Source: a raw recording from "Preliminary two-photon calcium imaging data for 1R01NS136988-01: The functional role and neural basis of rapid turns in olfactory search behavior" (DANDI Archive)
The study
GLNO neurons carry self-motion information through the paired noduli of the fly central complex to the EPG compass neurons, which track heading. The authors image left and right GLNO neurons in tethered flying Drosophila during mechanical or visual stimulation simulating rotation at different speeds, to ask how mechanosensation helps estimate self-rotation in rapid flight turns.

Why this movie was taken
It is one of many recordings, from the visual yaw motion set; nobody chose it for what it shows. Female sub-24, 3 days old, UAS-GCaMP7f;UAS-tdTomato x Gal4-R76E11. Left panel: GCaMP7f, brighter with calcium. Right panel: tdTomato, activity-independent reference, same field; the channels were assigned from their dynamics because the file's labels appear swapped. The two noduli lie one above the other; which is the fly's left is not stated. The clip is an excerpt (raw frames 867-1808 of 3104, about 15.7 per s), 6 averaged per frame, about 0.38 s apart, 0 to 59.67 s. Background subtracted, smoothed, enlarged 4x; fixed contrast set separately per panel; motion and bleaching not corrected. Stimulus times, wing movements and scale are not given; the view may be rotated or mirrored.

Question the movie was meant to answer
Does GLNO calcium in the two noduli change during a flight session with visual yaw motion, and if so how, when and on which side, compared with the reference?

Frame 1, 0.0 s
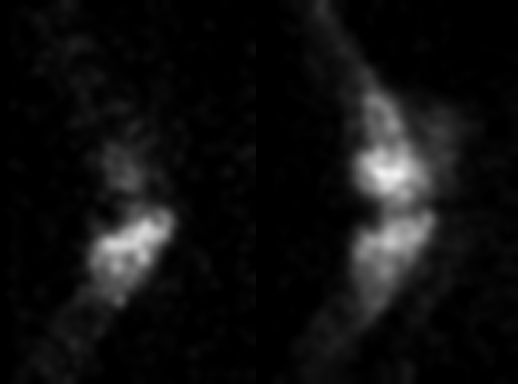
Left and right GLNO neurons each send an axon into one of the paired noduli, the small midline neuropils of the central complex. In tdTomato, both terminal arbors are filled and abut at the midline, each with a tapering neurite running laterally. Other work indicates that GLNO cells gather self-motion signals in the lateral accessory lobe and contact PEN neurons in the noduli, which shift the EPG heading bump as the fly turns. Turn direction could then be encoded as a left-right difference in GLNO activity, which visual yaw motion is meant to probe here; which side the fly is turning toward, if any, is unknown.

At the start the pair is strongly unbalanced. The lower nodulus has high GCaMP7f calcium, strongest in a band across the part of the arbor nearest the midline and patchy behind it, whereas the upper is barely above background. Unequal labelling does not explain this, because tdTomato is at least as bright in the upper nodulus. The lower terminals are therefore probably more active now, through ongoing yaw drive, a turn the fly is attempting, or a standing difference in baseline calcium. One frame cannot separate these; a later reversal would argue against a fixed bias.

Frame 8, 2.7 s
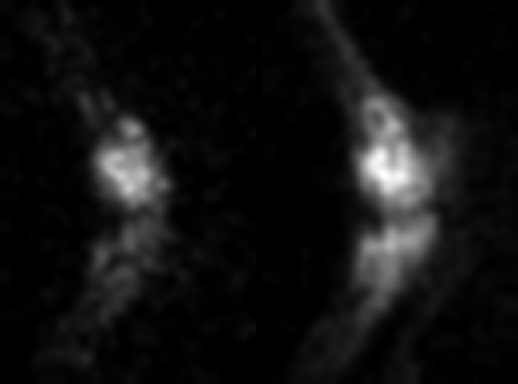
The GLNO pair has swapped sides: the lower nodulus lost its calcium and the upper one switched on. The lower terminals stayed high until about 1.1 s, then declined over roughly 1.5 s to a weak, patchy signal. By 2.3 s the two noduli were similarly dim, and within the next frame, about 0.4 s, GCaMP7f doubled across the upper arbor. tdTomato held its shape and changed by only about a tenth on each side, so tissue movement or a focus shift does not explain the exchange.

This reversal argues against the fixed bias considered earlier. The order suggests that drive to the lower GLNO cells ended before strong drive to the upper ones began, with the slow fall partly reflecting calcium clearance and GCaMP7f unbinding, and the fast rise a sudden onset of firing. A yaw stimulus that stopped and then reversed would fit, as would a change in the fly's own attempted turning; without stimulus or wing records these cannot be separated.

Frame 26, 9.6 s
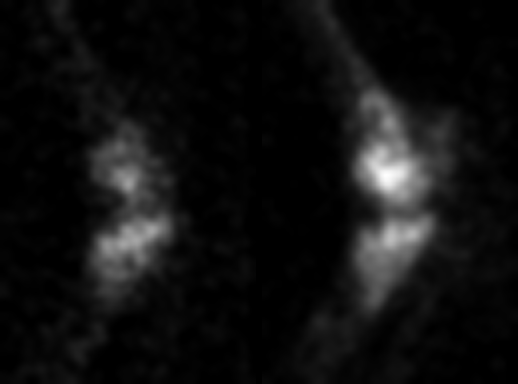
The upper GLNO terminals were active in three bouts, the last weak and brief, before the balance tipped back to the lower nodulus. Upper GCaMP7f was high at 3.8 s, halved to match the lower at 5.0 s, strong again from 5.4 to 8.0 s, and level with the lower at 8.4 s. It then partly recovered by 9.2 s while the lower kept moderate calcium. The lower arbor had been almost dark in the first two bouts. By 9.6 s it is the brighter one, strongest again in the band next to the midline. tdTomato brightens by a tenth or so on whichever side is active, which looks more like slight GCaMP7f leakage into the reference than movement, and is far too small to produce these opposite swings.

This suggests a push-pull pair: each side holds some calcium when the two are balanced, and the lower side falls below that level while the upper is strongly driven. The lower decline reported earlier may therefore include active suppression as well as calcium clearance. Opposite inputs to the two sides, or mutual inhibition, would explain this. Repeated yaw sweeps or turning attempts remain equally possible causes.

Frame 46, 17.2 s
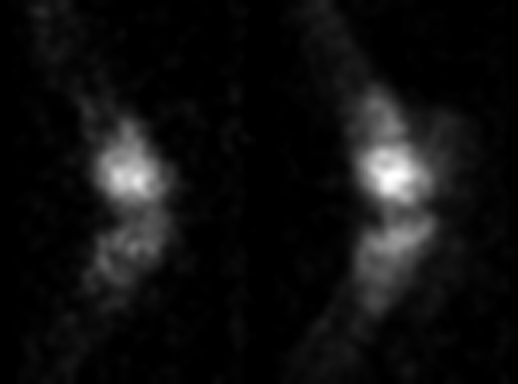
The GLNO pair reverses twice, swings fully toward the lower nodulus, and then shows both sides active together. The lower terminals still lead, fading, at 10.7 s; the upper ones then take a brief bout peaking at 11.5 s while the lower darken. Between 11.9 and 12.2 s the lower arbor surges, and it stays near its highest from 12.6 to 13.8 s while the upper drops to near background. The upper side switches on again from 14.5 s. At 15.3 s both arbors hold substantial calcium; the upper then sinks to a faint signal at 16.4 s, and at 16.8 s the two are again strong and almost equal before the upper leads at 17.2 s.

The full lower bout shows that suppression works both ways, each side falling low while its partner is strongly driven. The shared activity shows that the opposition is not obligatory: both GLNO populations can carry calcium at once, which a strict either-or switch would not allow. An input common to both sides could do this, although fast alternation blurred by frame averaging and slow indicator decay could mimic it. tdTomato changes stay much smaller than these swings. The differing bout strengths could reflect different yaw speeds or the fly's own turning effort.

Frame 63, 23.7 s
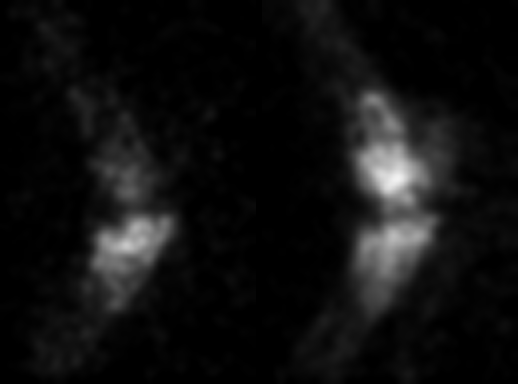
The upper GLNO terminals hold one sustained bout, release, fire a shorter one, then give way to the lower side. Upper GCaMP7f stays high from 17.2 to 20.3 s while the lower arbor drops quickly at first and then sinks gradually to near background. By 20.7 s the upper has dimmed and the lower has recovered, mainly in its midline band; by 21.4 s the upper is strong again and the lower weak. The upper is fading and the lower recovering at 22.6 s; the lower leads from 22.9 s and is dominant at 23.7 s.

The lower side's slow tail during steady upper activity supports the suspected lag. Withdrawn drive followed by slow calcium clearance could produce it, as could gradual inhibition. In the shorter bout the lower arbor does not darken as far, as expected if suppression needs time to develop. tdTomato in the lower nodulus falls and rises in step with its calcium, by far less than GCaMP7f, so it cannot account for the reversal. The unequal bout lengths show no simple regular alternation, which fits either varied yaw stimuli or the fly's own turning.

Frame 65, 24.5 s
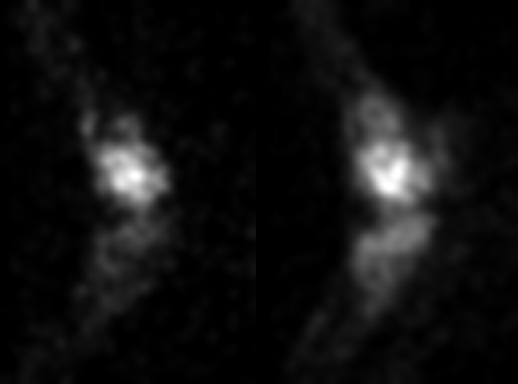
The GLNO pair reverses from lower to upper dominance in under a second, ending the lower side's bout. By 24.1 s the lower arbor has lost about a quarter of its GCaMP7f signal while the core of the upper arbor has begun to brighten. By 24.5 s the upper terminals are strongly active, with calcium also visible in a short stretch of neurite beside them, and the lower arbor is weak but not dark.

The two changes overlap here, so the dim gap between them in the first reversal is not a fixed feature of the circuit. The lower side also falls faster than the roughly 1.5 s seen then, so calcium clearance and GCaMP7f unbinding alone probably did not set that slower decline; drive may have been withdrawn gradually. An abrupt yaw reversal or a rapid turning attempt could explain the quick switch. tdTomato dims by about a quarter in the lower nodulus, in step with its calcium as before, but the upper more than doubles and tdTomato cannot account for that rise.

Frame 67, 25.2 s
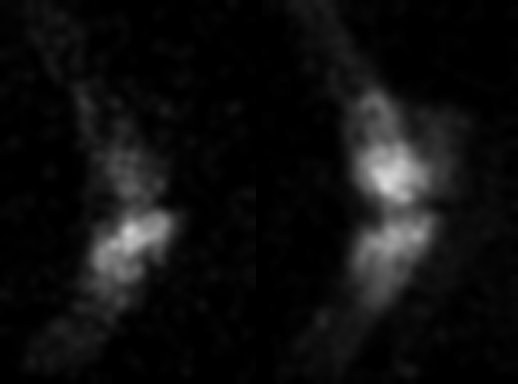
The GLNO pair flips straight back to the lower nodulus, so the upper side's activity was only a brief burst between two lower bouts. Upper GCaMP7f falls by about half within 0.4 s, as the lower arbor doubles, brightest along its midline band. By 25.2 s the lower terminals are strongly active throughout and the upper ones hold only faint, patchy calcium.

Lower to upper and back took about 1.5 s, much faster than the multi-second bouts before. The upper terminals' rapid fall supports the view that calcium clearance and indicator unbinding did not set the slower declines. The near-simultaneous exchange again fits opposed drive or mutual inhibition. A rapid turning attempt is a plausible cause, though a brief yaw reversal would look the same. tdTomato follows each side weakly, as in earlier exchanges, but the GCaMP7f changes are far larger.

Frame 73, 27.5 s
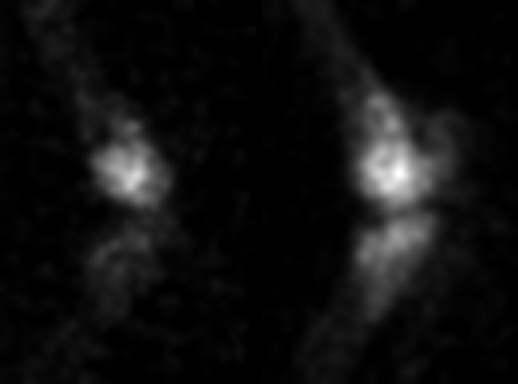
The lower GLNO terminals hold their bout for just over a second, then hand over to the upper side in a graded exchange. Lower GCaMP7f stays high to 26.4 s while the upper arbor remains faint, then drops sharply by 26.8 s as the upper rises slightly. At 27.2 s the lower is weak and the upper moderately active; by 27.5 s the upper is strongly active and the lower nearly dark.

The upper side's small rise as its partner falls, followed by a much larger one, suggests two steps: release from suppression toward its resting level, then excitation. A single ramp of opposed drive would look similar at this sampling. The handover takes about 1.1 s, slower than the preceding flips, so exchange speed varies, perhaps with how abruptly the yaw stimulus or the fly's attempted turn reverses. tdTomato brightens slightly in the upper nodulus at the end, too little to explain the switch.

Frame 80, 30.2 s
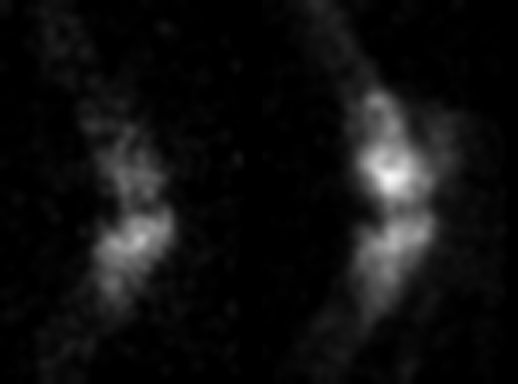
The upper GLNO terminals build up and hold a bout of about two seconds, then hand over to the lower side. Upper GCaMP7f rises further from 27.5 s to a plateau by about 28.3 s, with calcium also visible in the adjoining neurite, and holds to 29.5 s while the lower arbor stays faint. By 29.8 s the upper has lost about a third of its signal and the lower has jumped to a similar intermediate level; by 30.2 s the lower leads and the upper is weak but not dark.

The continued rise after onset could mean increasing drive, or calcium accumulating during steady firing. At the handover the lower side recovers while the upper still holds considerable calcium, which fits opposed inputs or graded mutual inhibition better than strict winner-take-all, although indicator decay and averaging could create some of that overlap. tdTomato shifts by 15 to 25 per cent in the same directions, against two- to threefold GCaMP7f changes, so the exchange reflects activity, whether from yaw reversal or the fly's own turning.

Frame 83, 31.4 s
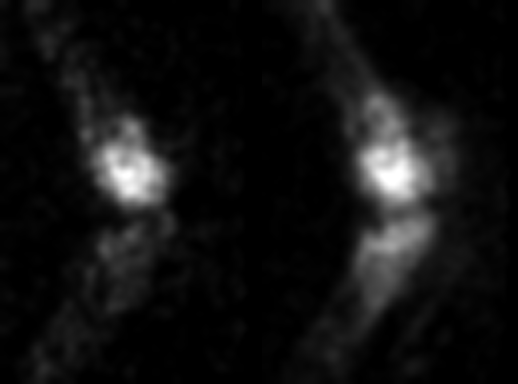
The lower GLNO terminals get only a short bout before the upper ones take over again. At 30.6 s lower GCaMP7f is still high, especially in the midline band, while the upper has sunk a little further. By 31.0 s the upper arbor is strongly active while the lower still holds an intermediate level; by 31.4 s the upper is brighter still, with calcium in its neurite, and the lower is faint.

Here the upper rise and the lower fall overlap closely, each more or less half complete at 31.0 s, unlike the handover near 27 s, so the two-step release I suggested there is not a general rule. Upper excitation apparently need not wait for the lower side to fall silent, which suits opposed inputs, or upper cells inhibiting the lower. Residual calcium and averaging could also produce the overlap. tdTomato brightens by about a fifth in the upper nodulus, far too little to explain a more than threefold GCaMP7f rise. A brief yaw reversal or a short turning attempt could shorten the lower bout this way.

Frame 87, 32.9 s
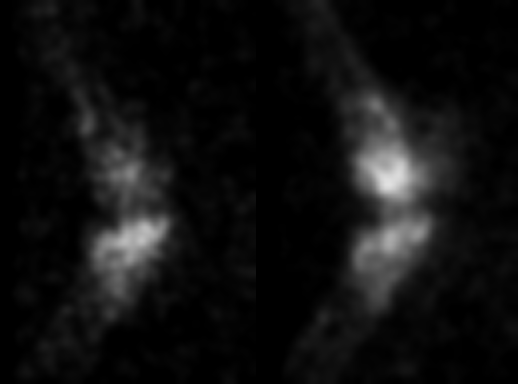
The upper GLNO terminals finish a bout of about a second and hand over gradually to the lower side, which starts to recover before its partner visibly weakens. Upper GCaMP7f stays high to 32.1 s. The lower arbor is almost dark at 31.7 s but has already regained weak calcium by 32.1 s. The lower side then climbs through an intermediate level at 32.5 s, as the upper dims, and leads by 32.9 s, mainly in its midline band, while the upper keeps weak, patchy calcium.

Here the incoming side leads, whereas the outgoing side led near 27 s, so the order is not fixed. The lower side's early recovery suggests that its input changed without waiting for the upper to fall silent, as graded opposed drive would predict. Mutual inhibition remains possible, because slow indicator decay or display saturation could hide an early drop in upper firing. tdTomato dims modestly in the upper nodulus, too little to explain its loss. A slowing and reversing yaw stimulus or turning attempt would fit.

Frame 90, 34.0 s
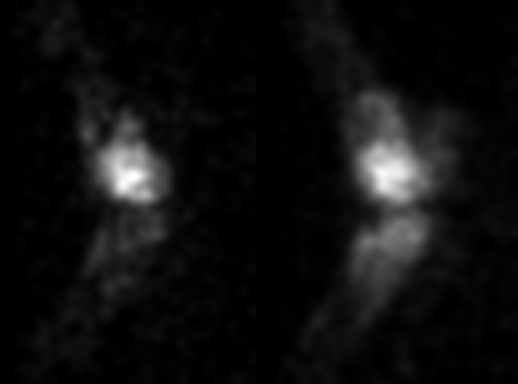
The lower GLNO terminals abandon their bout early, and the upper ones take over within about a second. Lower GCaMP7f is already falling at 33.3 s while the upper arbor is still weak and patchy. By 33.7 s both hold moderate calcium, the upper slightly more, and by 34.0 s the upper is strongly active while the lower is faint.

This time the outgoing side leads, as near 27 s, whereas the incoming side led the last handover. The lower fall begins without visible upper activation, so inhibition by upper GLNO cells is unlikely to have started it; withdrawn or reversed input is a simpler explanation, though mutual inhibition may sharpen the later exchange. The variable order suggests inputs to the two sides that are opposed but not rigidly locked together, although 0.38 s sampling limits this. tdTomato again follows each side's calcium weakly, too little to explain the swap.

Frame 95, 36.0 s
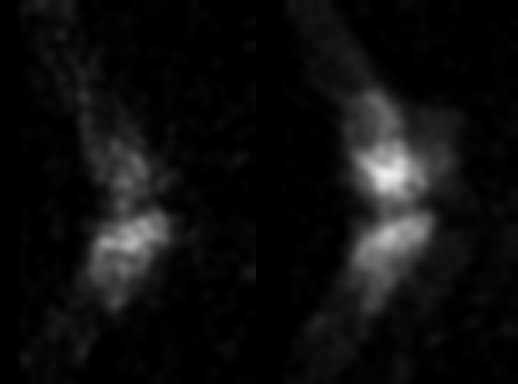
The upper GLNO terminals hold their bout for just over a second more, then hand over to the lower side in about 0.8 s. Upper GCaMP7f stays high to 35.2 s while the lower arbor stays faint. By 35.6 s both hold moderate calcium, and by 36.0 s the lower leads across its midline band and the arbor behind it, leaving the upper weak and patchy.

Neither side clearly leads this exchange, unlike the previous two, so drive probably crossed from one side to the other within one or two sampling steps. Opposed input reversing together explains this simply, although mutual inhibition could look the same. Since about 27 s the upper bouts have outlasted the completed lower ones, and the last handovers to the lower side came roughly 3 s apart. That could reflect asymmetric yaw sweeps or a turning bias in the fly, but there are too few cycles to call it periodic. tdTomato changes by 15 to 20 per cent in step with each side, against roughly threefold GCaMP7f changes.

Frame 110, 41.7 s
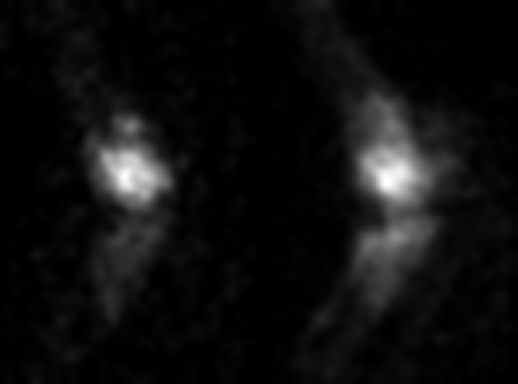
The lower GLNO terminals settle into a long, moderate bout of roughly four seconds, then yield to the upper ones in a faltering takeover. Lower GCaMP7f fluctuates at an intermediate level to 40.2 s, dipping to match a small upper recovery at 37.1 s, while the upper arbor otherwise sinks to faint. By 40.5 s the upper is strongly active with the lower still moderate. At 40.9 s the upper slips back and the lower edges ahead; by 41.7 s the upper is strong and the lower faint.

This long bout breaks the roughly 3 s spacing and the tendency for upper bouts to last longer, so neither was a stable rhythm or bias. The moderate level suggests weaker drive, perhaps slower yaw or a gentle turning effort, interrupted near 37 s. The failed first takeover, with both sides carrying calcium together, shows that a sudden upper onset does not by itself silence the lower side. Wavering opposed input fits this better than a latching switch, though mutual inhibition may help settle the outcome. tdTomato dims in both noduli near 39.4 s and a small tissue shift accompanies 40.9 s, but neither can produce the opposite GCaMP7f changes.

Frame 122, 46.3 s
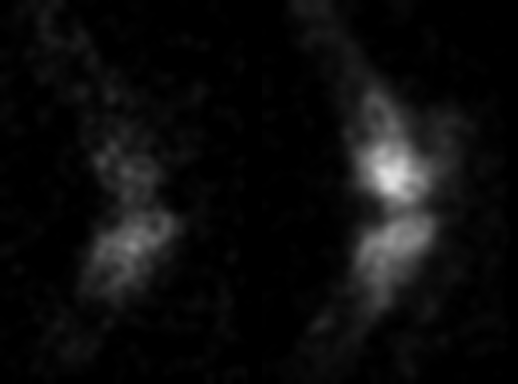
The upper GLNO terminals stay dominant for most of this interval, interrupted by one partial relaxation, and then yield to the lower side. Upper GCaMP7f is strong to 42.5 s. At 43.2 s it drops to a moderate level as the lower arbor rises to nearly match it, and by 44.0 s the upper is strong again and the lower faint. The upper then weakens clearly by 45.5 s while the lower is still faint, and by 46.3 s the lower leads at a moderate level.

The mid-bout dip resembles a return toward the balanced state rather than a full reversal, suggesting the pair reports graded drive instead of flipping between two states. A brief slowing of yaw or a pause in turning effort would do this, though a quick flip between samples could be missed. In the final handover the outgoing side leads, so its fall probably reflects lost drive rather than inhibition by an active partner. tdTomato dims modestly in the upper nodulus by 46.3 s, following its calcium as before, far too little to explain a fourfold GCaMP7f fall.

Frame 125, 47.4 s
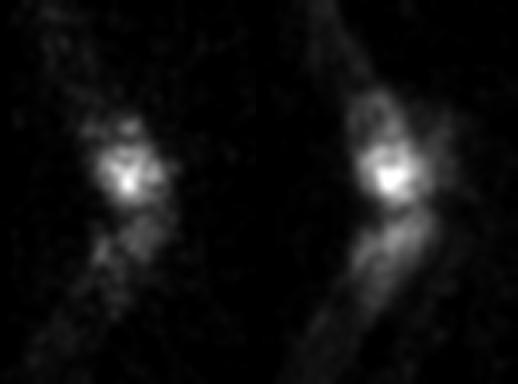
The lower GLNO terminals manage only a moderate bout of about a second before the upper ones switch on strongly. Lower GCaMP7f brightens by 46.7 s and stays moderate at 47.0 s, mainly in its midline band, while the upper arbor keeps weak calcium and begins to recover slightly. Within the next 0.4 s the upper core becomes strongly active and the lower falls to a weak, patchy signal.

As at 40.5 s, a strong upper surge follows only moderate lower activity. The upper side was never fully silenced here, so its surge is unlikely to be a rebound from deep suppression; new excitatory drive, with input withdrawn from or inhibiting the lower side, is a better explanation. An abrupt yaw reversal or a rapid turning attempt would supply it. tdTomato rises by about a fifth in the upper nodulus by 47.4 s, in step with its calcium as in earlier exchanges, whereas GCaMP7f more than doubles.

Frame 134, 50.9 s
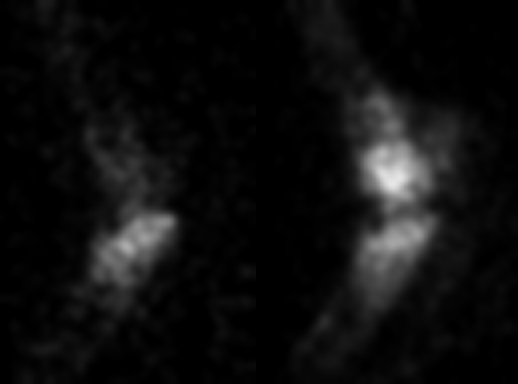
The upper GLNO terminals hold their bout for about 1.5 s more, then hand over slowly to the lower side through a dim, near-balanced state. Upper GCaMP7f peaks around 47.8 to 48.2 s, with calcium in the adjoining neurite soon after, and is still strong at 49.0 s as the lower arbor fades almost to background. By 49.7 s the upper has lost more than half its signal and the lower has regained weak calcium. At 50.1 s both are weak, the lower slightly ahead; it leads clearly by 50.5 s and further by 50.9 s, brightest along its midline band, with the upper faint.

The lower side's recovery as upper activity subsides, before it becomes dominant, fits release from suppression toward a resting level, followed by excitation. Faster falls seen earlier show that GCaMP7f decay alone does not set this pace, so drive probably changed gradually, as when yaw or turning effort slows, pauses and reverses. tdTomato dims modestly in the upper nodulus, too little to explain its loss.

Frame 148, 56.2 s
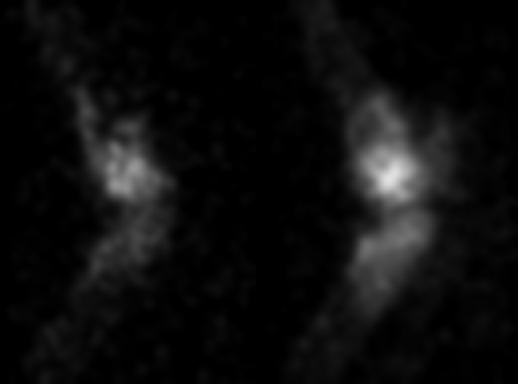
The lower GLNO terminals peak, then lose their calcium unevenly over about four seconds, and the upper terminals switch on only after both sides reach a dim balance. Lower GCaMP7f is highest at 51.6 s, mainly in the midline band, weaker by 52.4 s with a partial recovery, and moderate at 53.6 and 54.3 s, while the upper arbor stays faint. At 55.5 and 55.8 s both are weak and nearly equal; by 56.2 s the upper core is clearly active and the lower holds weak calcium.

The lower side decays without visible upper activation, so waning drive, or adaptation to steady drive, explains it better than inhibition by active upper GLNO cells. A slowing yaw stimulus or fading turn effort, followed by reversal, would fit. This balance is dimmer than earlier ones, with the upper arbor as low as during lower bouts, so the pair does not return to one fixed resting level.

From 53.6 to 55.5 s the upper neurite shows calcium while its arbor is faint. Terminals might be suppressed locally, but a focus shift could also reveal the neurite, and tdTomato softens and dims across the upper arbor from about 52.4 s. That cannot explain the exchange at 56.2 s, when upper GCaMP7f more than doubles against an almost unchanged reference.

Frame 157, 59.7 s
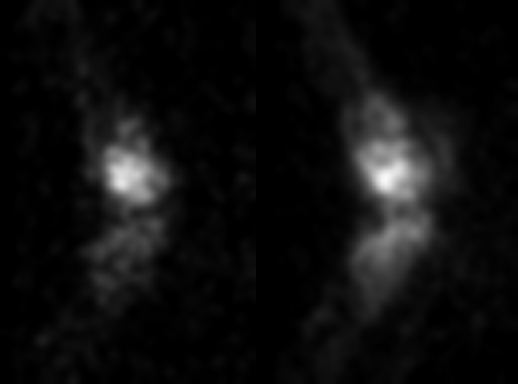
The upper GLNO terminals complete their takeover, yield briefly to the lower side, then become strongly active again as the excerpt ends. At 56.6 s the upper leads while both arbors hold appreciable calcium, the lower having risen alongside it; by 57.4 s upper GCaMP7f is high and the lower faint. The lower regains weak calcium by 58.1 s while the upper is still strong, and edges ahead at 58.9 and 59.3 s, mainly in its midline band. By 59.7 s the upper is strong and the lower weak.

The shared activity at 56.6 s and the shallow exchange near 59 s argue again for graded, opposed drive over a strict two-state switch. Across the excerpt either side can dominate, with irregular bout lengths; this recording alone cannot separate yaw stimulation from the fly's own turning.

The upper neurite is now faint beside an active arbor, while tdTomato shows altered texture, which favours a focus shift for the earlier neurite mismatch. tdTomato brightness changes stay too small to explain the exchanges.

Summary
Left and right GLNO neurons form a push-pull pair, each filling one nodulus. In other work they carry lateral accessory lobe input, probably inhibitory, to the PEN neurons that shift the EPG heading estimate (PMC9477501); PEN calcium flip-flops between the noduli in walking flies' turns (PMC5440168). Here GCaMP7f calcium alternates between the two terminal arbors throughout, with more than twenty changes of lead. The lower dominates at 0 s; the upper takes over by 2.7 s and fires bouts near 3.8, 6-7 and, weakly, 9.2 s. A brief upper bout at 11.5 s precedes a full lower bout at 12.6-13.8 s, and the upper holds from 17.2 to 20.3 s. Lower to upper and back takes about 1.5 s (23.7-25.2 s), with repeated handovers to 36 s. The lower holds a moderate bout of about four seconds before a faltering upper takeover (40.5-41.7 s). Dominance keeps switching until the upper leads at 59.7 s. The opposition is strong but graded: the sides match at 5.0, 8.4, 37.1, 43.2 and 55.8 s, and both are active together at 15.3 and 16.8 s. Opposed inputs, mutual inhibition or both could produce this.

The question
Largely answered. GLNO calcium clearly changes in both noduli, mostly in opposite directions (correlation about -0.76): the lower is high and the upper low at 0 and 13.4 s, with the reverse at 24.5, 31.4 and 59.7 s. tdTomato changes far less, about 10 to 25 per cent at exchanges, in step with GCaMP7f on each side and not in neighbouring tdTomato-only tissue. That looks mainly like leakage of GCaMP7f light into the reference, added to a slow decline of about a fifth; neither can explain repeated opposite swings. Exchanges take from under half a second to several seconds. Stimulus and wing records are missing, but two other flies shown visual yaw alternate at closely similar times when matched by session frame (correlations about 0.8 over 0-20 s and 0.6 over 36-60 s). This favours a shared yaw sequence, acting directly or by evoking turns, over purely spontaneous turning. The overlaps are short, and one of two mechanosensory flies also matched partly by session frame (about 0.5), the other not at all. Which side is the fly's left remains unknown.

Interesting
1. Calcium sometimes falls on one side before its partner visibly activates (33.3, 45.5, 51.6-55.5 s). Withdrawn drive or adaptation could start the fall, without inhibition from the partner. Moderate confidence, given 0.38 s sampling. Silencing one side's GLNO cells while imaging the other faster would test this.

2. Each arbor often drops below its balanced level during partner bouts, as if resting drive were removed. This would let the left-right difference report turns with both excitation and suppression. Low to moderate confidence: at 55.8 s both sides sit together near the suppressed level, so there is no single resting level, and baseline and focus drift complicate it. Electrophysiology during rest and opposite yaw directions would test it.

3. The two sides are sometimes strongly active together (15.3, 16.8 s), so the pair may carry a shared signal besides the turn difference. Low confidence: alternation faster than the frame averaging, plus slow indicator decay, could mimic it. Analysing the unaveraged frames against the stimulus record would test it.

